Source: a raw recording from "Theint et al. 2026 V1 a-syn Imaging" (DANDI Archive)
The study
Lewy body dementias involve alpha-synuclein aggregates in cortical neurons and impaired visual perception. The authors injected primary visual cortex (V1) of Thy1-jRGECO1a mice with alpha-synuclein pre-formed fibrils, which seed aggregates, or a control solution, then imaged the awake mice through a cranial window over the following months.

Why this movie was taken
It is one of many recordings of spontaneous or grating-evoked activity, not chosen for what it shows. This one is spontaneous activity in front of a black screen, 3 months after injection; the file does not say which injection the mouse got. The mouse is awake and head-fixed; the field is in upper layers of V1. Two-photon imaging of jRGECO1a, a red calcium indicator that brightens in neurons and their processes when they fire; it does not report aggregates. Left: fluorescence, fixed contrast. Right: same field, dF/F above each pixel's 30th percentile in this clip, black 0% to white +60%; faint flickering grain is photon noise. Pixels 1.1 µm. Excerpt of 600 of 3000 raw frames (10 Hz), 4 averaged per frame: 150 frames, 0.4 s apart, 0 to 59.6 s. Frames were rigidly aligned; motion in depth remains and bleaching is uncorrected. Smoothing and averaging blur brief or small events.

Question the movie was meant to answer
What spontaneous activity, if any, occurs in this field without patterned visual stimulation, where and when, as part of asking whether alpha-synuclein pathology affects activity?

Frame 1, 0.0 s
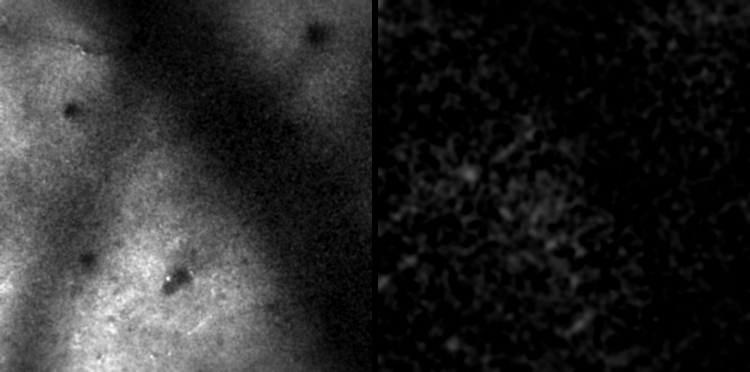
The upper layers of primary visual cortex in this awake mouse are close to quiet as the clip opens. Excitatory neurons here, mostly pyramidal cells in Thy1 lines, carry jRGECO1a. When they spike, calcium enters through voltage-gated channels, binds the indicator and brightens it within tens of milliseconds. In V1 neurons of four Thy1-jRGECO1a lines the signal then halved in only 110 to 180 ms [PMC6181368], so after one 0.4 s step little of a brief event should remain. Most of the resting fluorescence comes from neuropil, the dense felt of dendrites and axons, with few distinct cell bodies, which suggests a shallow plane. Broad dark bands crossing the tissue are probably shadows of surface vessels, whose blood absorbs light; the small dark holes are probably vessels diving into cortex. Little activity can be read beneath the bands.

With only a black screen in view, any firing should come mainly from recurrent cortical circuits, thalamic input and arousal or movement. The experiment asks whether seeded alpha-synuclein aggregates alter that activity, but neither aggregates nor treatment can be read here.

At this moment the neuropil wedge between the vessel shadows sits slightly above baseline in weak patches, with one brighter compact spot near its upper left edge and a fine straight process below the central vessel. Either may be a dendrite or small soma beginning or ending a transient; one frame cannot separate the weaker patches from noise.

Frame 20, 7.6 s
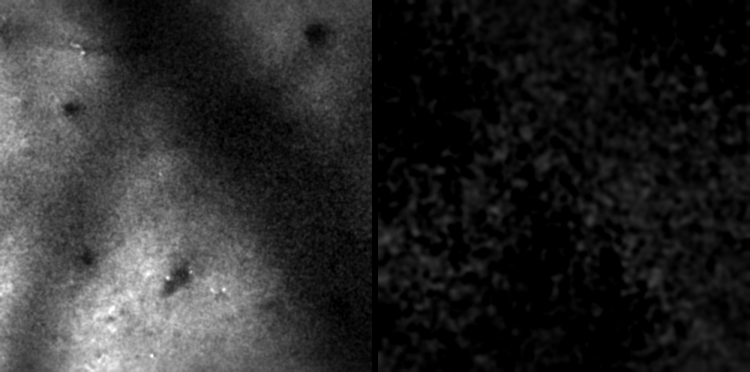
The neuropil fluctuates by several percent as a whole over these 7.6 s, but makes no sustained burst. Its main event comes first: by 0.4 s fluorescence drops about 10% everywhere, even in the vessel shadow where little neuronal signal is readable, and recovers by 1.2 s. A shared fall in neuropil calcium or a brief loss of collected light could both do this; vessels and puncta keep their places, so no in-plane displacement is evident. The opening spot and the fine process are gone in the same step, as a fast indicator allows.

A small structure just above the central vessel brightens at 2.4 s, reaches about 27% at 2.8 s and is nearly gone by 3.2 s, while the lower wedge around it stays dim; this is probably a brief transient. A left-edge structure flares at 3.2 s and then holds 20 to 30% from 6.0 to 7.2 s, probably from repeated spiking or dendritic input. Other spots last one frame and barely exceed the noise.

A diffuse lift of about 3% covers the left and central neuropil by 5.2 s. From 6.8 to 7.6 s the main vessel shadow lightens by about 9% relative to the tissue and narrows slightly, while the wedge dims. The surface vessel may be constricting, or shifting over the tissue.

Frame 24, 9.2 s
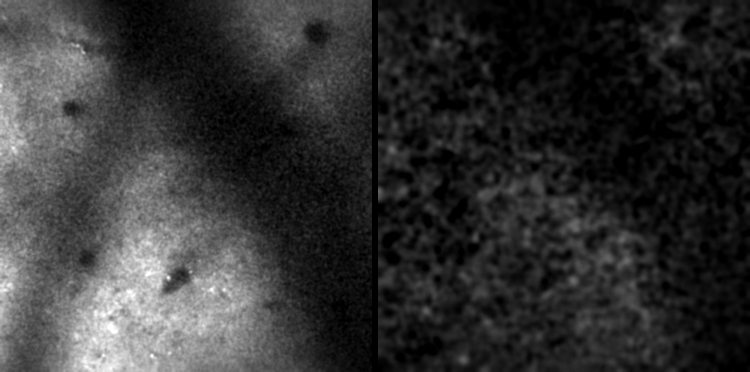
A small structure in the central neuropil wedge, above and beside the central vessel, probably had a brief calcium transient. It brightens to about 28% at 8.4 s against a wedge that was dim at 8.0 s, and is weaker but in the same place at 8.8 s. Unlike one-frame flickers, it dims in place as expected when calcium is cleared and unbinds from the indicator after one or a few spikes. It could be a small soma or a dendritic segment. A second structure near the left edge builds from 8.4 s and is still present at 9.2 s, so it too may be active.

By 9.2 s the neuropil rises by 4 to 7% across the wedge, on the left and beyond the main vessel shadow. Shared excitatory input, perhaps from an arousal change, could raise calcium in many dendrites and axons at once. The vessel holes and bright puncta stay where they were, which gives no support to displacement, although a small depth shift cannot be excluded from one plane. Whether the lift persists and decays will help separate them.

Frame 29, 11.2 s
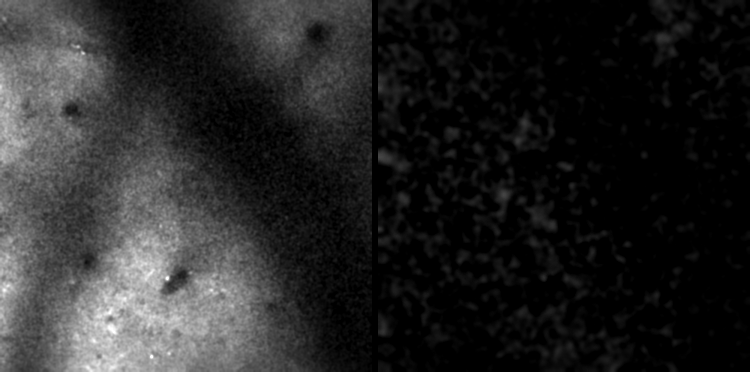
The structure that fired at 8.4 s, above and beside the central vessel near the edge of the main vessel shadow, probably fires again. It reaches about 32% at 9.6 s, holds at 10.0 s and is gone by 10.4 s, while its surroundings are already dimming, so a field-wide change alone does not explain it. Renewed spikes in a small soma, or local calcium entry into a dendrite crossing the plane, would fit. The left-edge structure follows a similar course, peaking near 27% at 9.6 s and fading by 10.4 s; the coincidence could reflect shared input but rests on one event.

The diffuse lift does not persist. It fades over about 1.2 s, slower than the indicator unbinds, so if it is neuronal the shared input declined gradually. From 10.4 to 11.2 s the main vessel shadow darkens by 5 to 7% while the left and wedge stay close to baseline. Widening of the surface vessel, which would absorb more light, fits that pattern better than a change in firing, since little neuronal signal is readable there.

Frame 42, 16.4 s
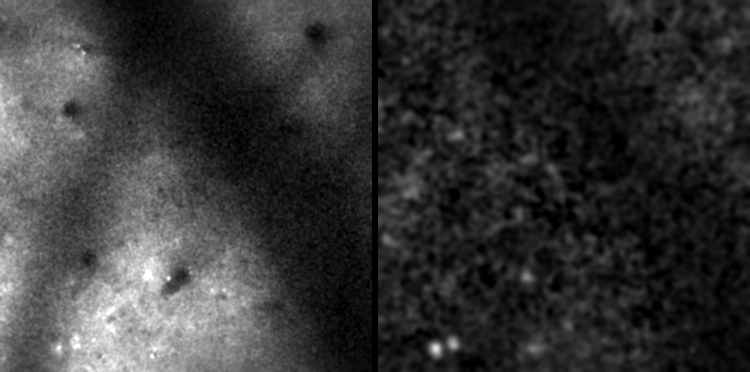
Two neighbouring compact structures in the lower left of the neuropil wedge, probably small somata or thick dendrites cut in cross-section, give the strongest signal so far. One is faint at 15.2 to 15.6 s, when the lower wedge is dim, then jumps to about 40% at 16.0 s and 50% at 16.4 s; its neighbour joins at 16.0 s and reaches nearly 40%. With an indicator that halves within 0.2 s, a signal held for 0.8 s needs repeated spikes or prolonged calcium entry. The pair may share input or belong to one cell. A decay in place would strengthen the case for firing.

Earlier, a structure near the top of the wedge brightens to about 31% at 12.0 s and halves by 12.4 s, probably a brief transient. An elongated segment low in the wedge brightens at 14.8 s, possibly a dendrite, but has faded by 15.6 s. A left-edge structure also builds to nearly 30% by 16.0 s.

The diffuse signal falls 6 to 8% everywhere at 12.8 s, even in the shadow, rebounds at 13.2 s, sags again at 14.0 to 14.4 s, and lifts by 4 to 9% at 16.4 s. Common changes in neuropil calcium or in collected light could both contribute; vessel outlines do not change at the dips.

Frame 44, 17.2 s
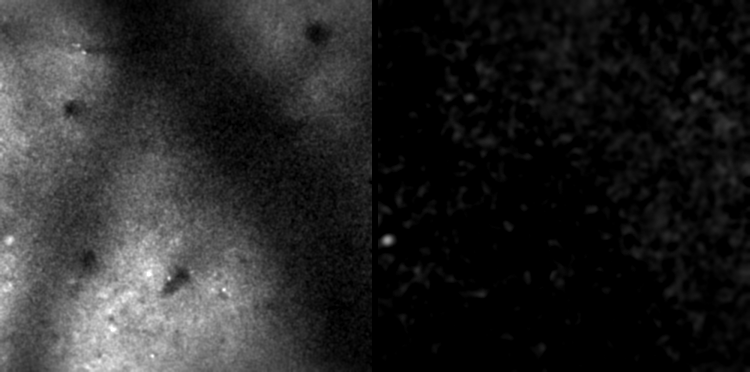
The two lower-left structures decay in place, as expected if they had been firing. The stronger one falls from about 50% at 16.4 s to 19% at 16.8 s and to near baseline by 17.2 s, and its neighbour fades faster. A loss of 60 to 80% in 0.4 s is what this indicator should show when spiking stops, since its half-decay in these lines is under 0.2 s. A small focus change could still add to it.

The neuropil falls by about 11% across the left and lower wedge to below baseline by 17.2 s, while the tissue beyond the main vessel shadow keeps a weak lift. The shadow itself lightens by 6 to 9% relative to the tissue at 16.8 to 17.2 s and narrows. The surface vessel may be constricting, or the brain may be tilting or sliding under it; uneven displacement therefore remains a fair reading of this interval. Being below baseline is not silence, because that baseline is only each site's 30th percentile.

A compact structure beside the central vessel holds until 16.8 s, then fades, and a short process above it appears only at 16.8 s. The left-edge structure climbs to about 34% at 17.2 s against the dimming, which supports sustained local firing.

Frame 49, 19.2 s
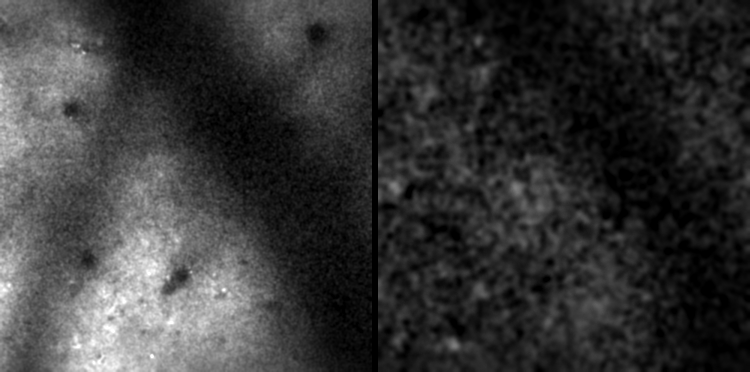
Two small structures, one near the top of the neuropil wedge and one beside it in the left-hand vessel shadow, probably fire briefly together at 18.0 s, reaching about 31 and 36%. Both stand out from a near-baseline surround and fall by half by 18.4 s, a decay in place that fits calcium clearance and indicator unbinding. They lie where the 12.0 s transient and the opening bright spot were, so each has probably been active before. Shared input could drive both, or they could be parts of one cell's dendritic tree; a single coincidence cannot decide. The shadow-side structure is near its surroundings by 18.8 s, then rises again modestly at 19.2 s, while the wedge structure stays faint and strengthens to 29%, perhaps firing again or partly riding the general rise.

The left-edge structure fades from about 34 to 6% between 17.2 and 18.4 s, which completes a transient lasting roughly 2 s.

At 19.2 s the neuropil lifts by 5 to 9% across the wedge, the left and the tissue beyond the main shadow. Weak shared excitation would do this. The vessel holes and puncta stay put during the lift, though a small depth shift cannot be ruled out.

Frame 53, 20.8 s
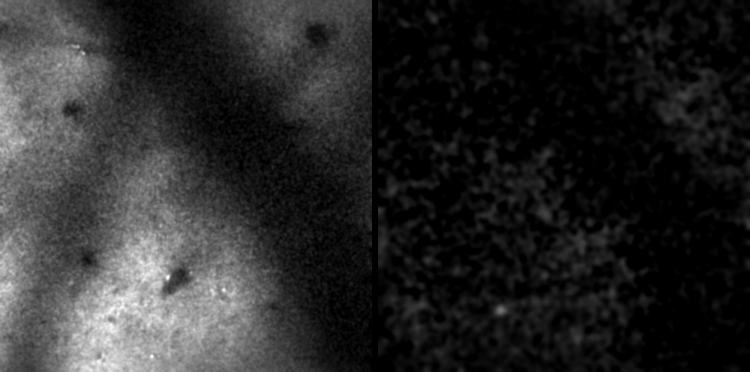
The neuropil's weak lift decays over about 1.6 s without becoming a circuit-wide burst. It falls step by step from 19.6 to 20.4 s, then to near baseline on the left by 20.8 s, while a patch beyond the main vessel shadow stays raised. Because the indicator itself would decay within a few tenths of a second, a decline this slow suggests weak shared input that tapers off. The vessel holes keep their outlines through the drop, so displacement need not be invoked, and the lasting patch may receive its own input or lie under a slightly changed shadow.

The wedge structure keeps its signal to 19.6 s, when its earlier partner in the left-hand vessel shadow brightens again to about 27%; both fade together at 20.0 s. A repeated near-coincidence modestly favours shared input or one cell's dendrites. One of the two lower-left structures that fired at 16.4 s peaks again near 28% at 19.2 s and fades gradually, compatible with a weaker transient.

At 20.8 s one compact structure in the lower-left wedge brightens to about 20% against the dimming, possibly a new local calcium transient; its decay remains to be seen.

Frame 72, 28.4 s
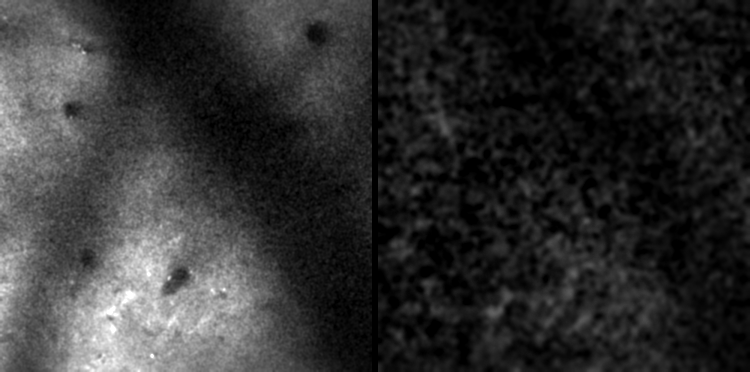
Individual structures fire clearly here, giving the best evidence so far for sparse local activity. A compact, three-cornered structure with short processes in the lower-left wedge rises from 22.8 s to about 48% at 23.2 s and falls to 17% by 23.6 s. It repeats from 26.8 s, reaches the +60% display limit at 27.2 s and drops to 25% at 27.6 s. The peaks are about 4 s apart, and only this structure lights up while the dark spot beneath it, the puncta and the vessel keep their places. It is probably a small pyramidal soma or a dendritic branch point spiking repeatedly; refocusing of the tissue would not pick it out alone.

Between these, the wedge-top structure gives its strongest transient, jumping to about 48% at 24.0 s and decaying through 31 and 19 to 12% by 25.2 s. The stepwise fade in place fits calcium clearance with declining spikes.

The 20.8 s spot lies slightly beside the three-cornered structure and is gone by 21.2 s, so it may be a neighbour or part of the same cell. The neuropil lifts at 22.8 to 23.2 s, falls about 7% below its usual level at 27.6 s and lifts again by 28.4 s, without a circuit-wide burst. A thin streak appears against the left-hand vessel hole at 28.4 s; one frame cannot tell a dendrite from a shifted edge.

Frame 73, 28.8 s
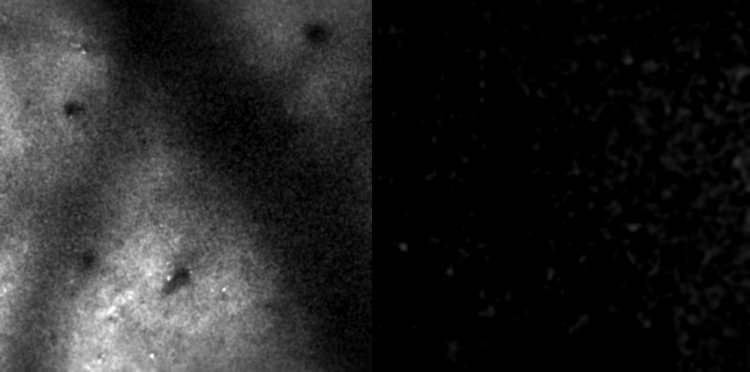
The neuropil dims abruptly across much of the field, and whether its calcium fell or the light collected from it did cannot be settled here. Between 28.4 and 28.8 s fluorescence drops about 11% across the left side and the wedge, about 7% beyond the main vessel shadow, and less under the shadow. A uniform loss of excitation light would have dimmed all of these alike, so part of the change is regional. If shared excitatory input stopped, a step like this is fast enough, because jRGECO1a in these mice halves in under 0.2 s. Ending below baseline is not an undershoot either, because the baseline is only each site's 30th percentile. A small depth shift or tilt from movement remains possible, but the central vessel, the vessel holes and the bright puncta keep their outlines and places, which gives it no direct support. Nothing shows that the neurons fell silent.

The three-cornered structure's residue drops from about 22 to 5% with the surrounding tissue, which is compatible with the end of its transient. The streak beside the left-hand hole vanishes too and lasted a single frame. A faint spot near the left edge is too weak to call firing.

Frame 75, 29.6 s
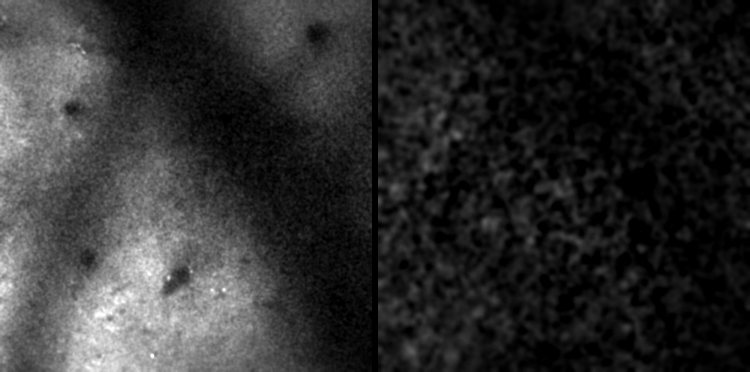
The neuropil recovers from its field-wide dip within about 0.4 s, so the dip was brief and the circuit was not lastingly silenced. By 29.2 s the signal is back near baseline on the left and in the lower wedge, and by 29.6 s it lies 2 to 5% above it there, with little change in the shadow. Returning shared excitation, perhaps accompanying a movement or arousal change, would do this, since the indicator rises and falls fast enough to follow it. A transient loss of collected light or a small depth shift would recover as quickly. The central vessel and the neighbouring puncta look the same before, during and after the dip, so the images do not single out displacement.

No single cell clearly fires. A diffuse spot near the bottom of the wedge at 29.2 s is gone by 29.6 s, and the faint left-edge spot from 28.8 s does not persist. The slightly brighter patches at 29.6 s barely exceed the grain, so they need to persist in place before they count as dendritic or somatic calcium.

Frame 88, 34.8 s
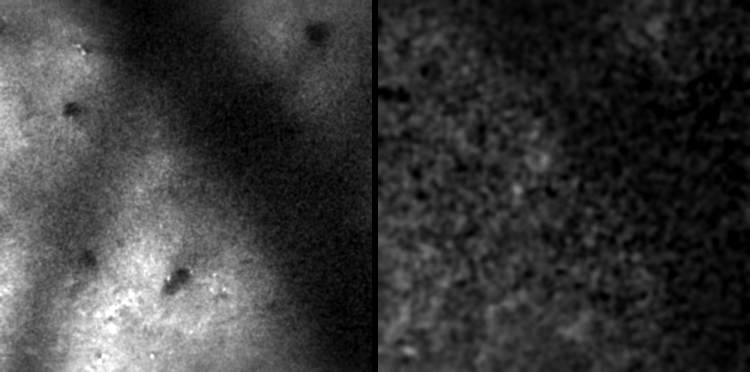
Several small structures fire in turn here. One at the bottom left, beyond the wedge's edge, jumps to about 46% at 30.8 s and fades through 39 and 22 to 13% by 32.0 s, a transient decaying in place; it fires again at 34.4 s, reaching 45%. The three-cornered structure that peaked at 27.2 s is active again, with separate peaks at 31.2, 32.0 to 32.4 and 33.6 s of roughly 30 to 40%. It falls to its surroundings in between, at 31.6 and 32.8 s, so this is repeated brief firing and not one slow decay. A neighbour at the bottom of the wedge brightens at 31.2 and 32.0 s, possibly through shared input.

The neuropil lifts at 30.8 to 31.2, 32.0 and 33.6 s, close to these peaks, so a common drive may reach the cells and the surrounding dendrites and axons together. The local signals are several times larger than the lifts of 2 to 7%, which therefore cannot account for them.

The 29.6 s patches do not persist, so I would not count them as firing. By 34.8 s the neuropil is up by 7 to 9% across the left and wedge. Two compact spots appear near the edge of the main vessel shadow: one is the wedge-top structure, the other is faintly ring-like, perhaps a soma whose nucleus lacks indicator.

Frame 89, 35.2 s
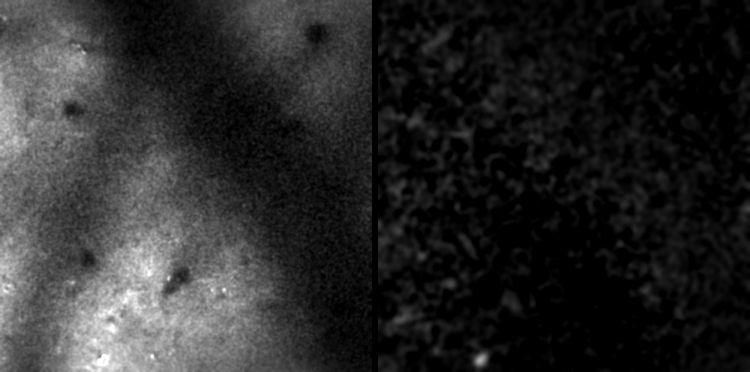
The neuropil's broad lift collapses within 0.4 s, most strongly where it was largest. Fluorescence falls about 12% in the lower wedge, 10% nearer its top and 7% on the left, but only a few percent beyond the main vessel shadow and hardly at all beneath it. An end to shared excitation could do this, because the indicator decays fast enough to follow. The shadow also becomes about 7% lighter relative to the tissue and narrower, so the surface vessel may be constricting or shifting. Vessel holes and puncta hold their places, and uneven tilt of the tissue is possible without being shown.

Against this dimming, one compact structure at the bottom left of the wedge strengthens to about 38%. It was already at 22% at 34.4 and 34.8 s and lit up in the same place at 31.2 s, so a small soma or thick dendrite is probably spiking. A slow decay in place would favour firing further. The bottom-left structure that peaked at 34.4 s is back at its surroundings.

The two spots near the main vessel shadow fade to a trace close to the grain, as brief transients in this indicator would, but one frame of brightness establishes neither as a firing cell.

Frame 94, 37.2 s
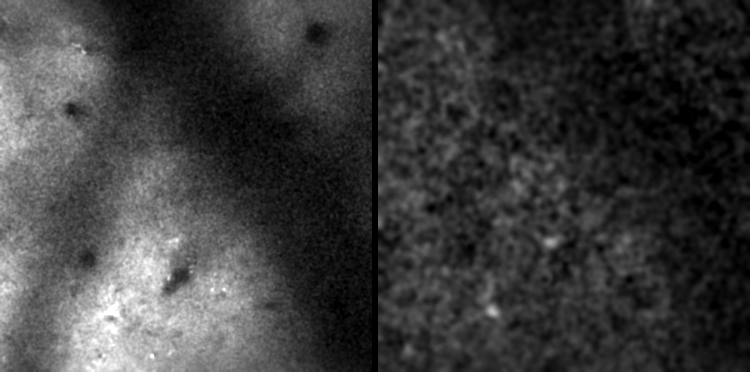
A dendrite-like process beyond the main vessel shadow, at the top of the field, probably has a calcium transient. It appears abruptly at 36.0 s at about 36%, then fades in place through 29 and 19 to 13% by 37.2 s. That orderly decay runs through both the field's dimmest moment and its rebound, which tissue moving out of focus and back would not readily produce, although displacement here cannot be excluded.

The neuropil falls 7 to 10% below baseline across the left and the wedge at 36.0 to 36.4 s, less beyond the shadow and hardly beneath it, recovers by 36.8 s and lifts by about 10% at 37.2 s. Fine structure matches the rest of the clip slightly less well at 35.6 to 36.4 s, and the vessel shadow stays light, so a displacement of about a micrometre or a tilt may contribute. Varying shared excitation is an alternative.

The structure at the bottom left of the wedge weakens from 38 to 24% at 35.6 s and is gone at 36.0 s, a decay that fits calcium clearance. Strong spots at the upper left and below a left-hand vessel hole peak at 35.6 s and are gone by 36.0 s.

A structure just above the central vessel climbs to 37% at 37.2 s, and the three-cornered structure in the lower-left wedge to 42%; both exceed the general lift and are probably starting to fire.

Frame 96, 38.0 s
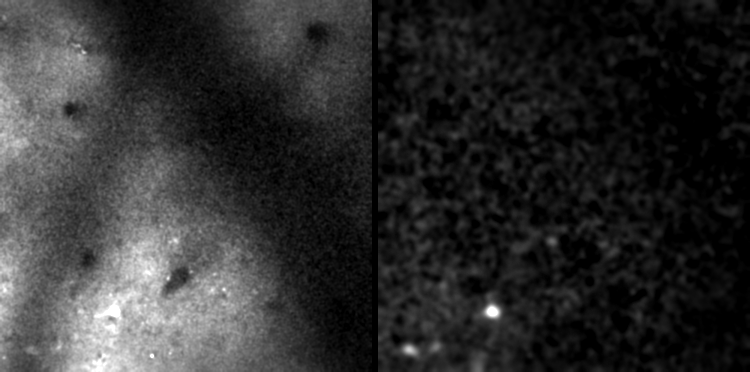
The three-cornered structure in the lower-left wedge fires strongly and repeatedly here. It climbs from about 42% at 37.2 s to the +60% display limit at 37.6 s and holds it at 38.0 s, while the surrounding neuropil falls from a lift of about 10% to 2 or 3%. A general rise cannot explain that, and with an indicator that halves in under 0.2 s a plateau lasting 0.4 s needs continuing spikes or prolonged dendritic calcium entry. The elongated process beside it does not brighten, and the central vessel and puncta keep their shapes, so refocusing is an unlikely cause.

A bottom-left structure, the one active at 30.8 and 34.4 s, also builds, from about 25% at 37.2 s to 46% at 38.0 s, and is joined at 38.0 s by a weaker neighbour and a short process at the wedge's bottom. They could share input with the three-cornered structure or belong to one arbor; their simultaneous rise cannot tell which.

The structure above the central vessel peaks near 37% at 37.2 s and stays at 23 to 25% through 38.0 s, outlasting the indicator's own decay, so its firing probably continues at a lower rate.

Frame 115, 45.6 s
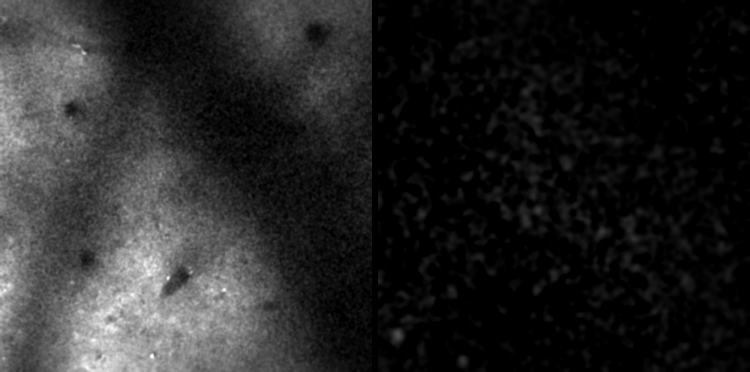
At least four small structures fire separately here, which is strong evidence for sparse local activity and not for a circuit-wide burst. The three-cornered structure decays from its 38.0 s peak to about 32% at 38.4 s and 12% at 38.8 s while the neuropil dims, then fires again at 40.0 s (31%) and 42.0 s (42%), fading each time. The structure at the bottom of the wedge brightens to 38% at 40.4 to 40.8 s, fires more strongly at 42.0 s, reaching 57%, decays to baseline by 43.2 s, and returns at 45.2 s (37%) before nearly vanishing by 45.6 s.

The structure above the central vessel peaks at 40.4 s and again, weaker, at 42.0 s. A left-edge structure peaks at 40.8 and 41.6 s and reappears at 44.4 s. The peaks near 40.4 and 42.0 s fall close together in several cells, so shared drive is likely to contribute.

The neuropil lifts by 3 to 7% at 40.8 s, drops to 3 to 5% below baseline at 41.2 s even beneath the vessel shadow, and lifts again at 42.0 to 42.4 s. The local signals dip at 41.2 s too, so a brief loss of collected light or a pause in shared input may be responsible. By 45.6 s the left and lower wedge dim slightly, and vessel outlines stay the same.

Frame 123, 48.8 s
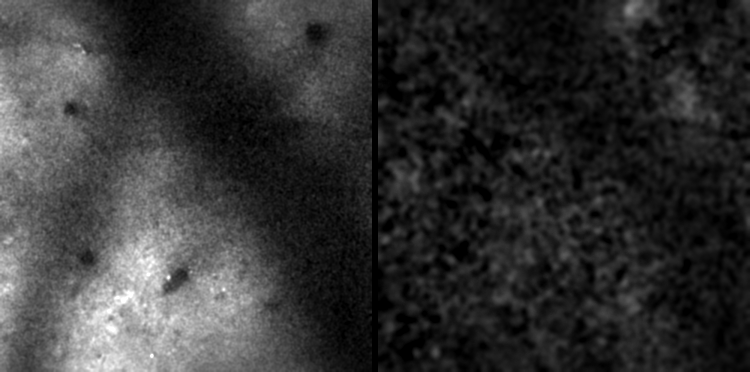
After a spell of weak dimming, the neuropil brightens abruptly and a few local structures become active. Fluorescence sits 3 to 8% below baseline everywhere at 46.4 to 46.8 s, shadow included, then lies 1 to 5% above it across the tissue on both sides of the shadow at 47.2 s. A shared onset of input or a recovery of collected light would both fit; the central vessel, the vessel holes and the puncta keep their shapes, so a change of focal plane is not evident.

An elongated structure in the lower-left wedge, next to but separate from the three-cornered one, brightens to about 21% at 47.6 s, 31% at 48.0 s and 29% at 48.4 s, then halves by 48.8 s. It is probably a dendrite whose calcium then clears. Two structures at the left edge behave alike: one peaks near 38% at 48.0 s and the other near 40% at 48.0 to 48.4 s, both much weaker one step later. These staggered local events argue for firing over a common refocus.

Beyond the shadow, two patches strengthen through 48.8 s. The upper one, reaching about 31%, lies where the dendrite-like process lit up at 36.0 s, so local input to that process is plausible; a change in the vessel shadow could add to the other.

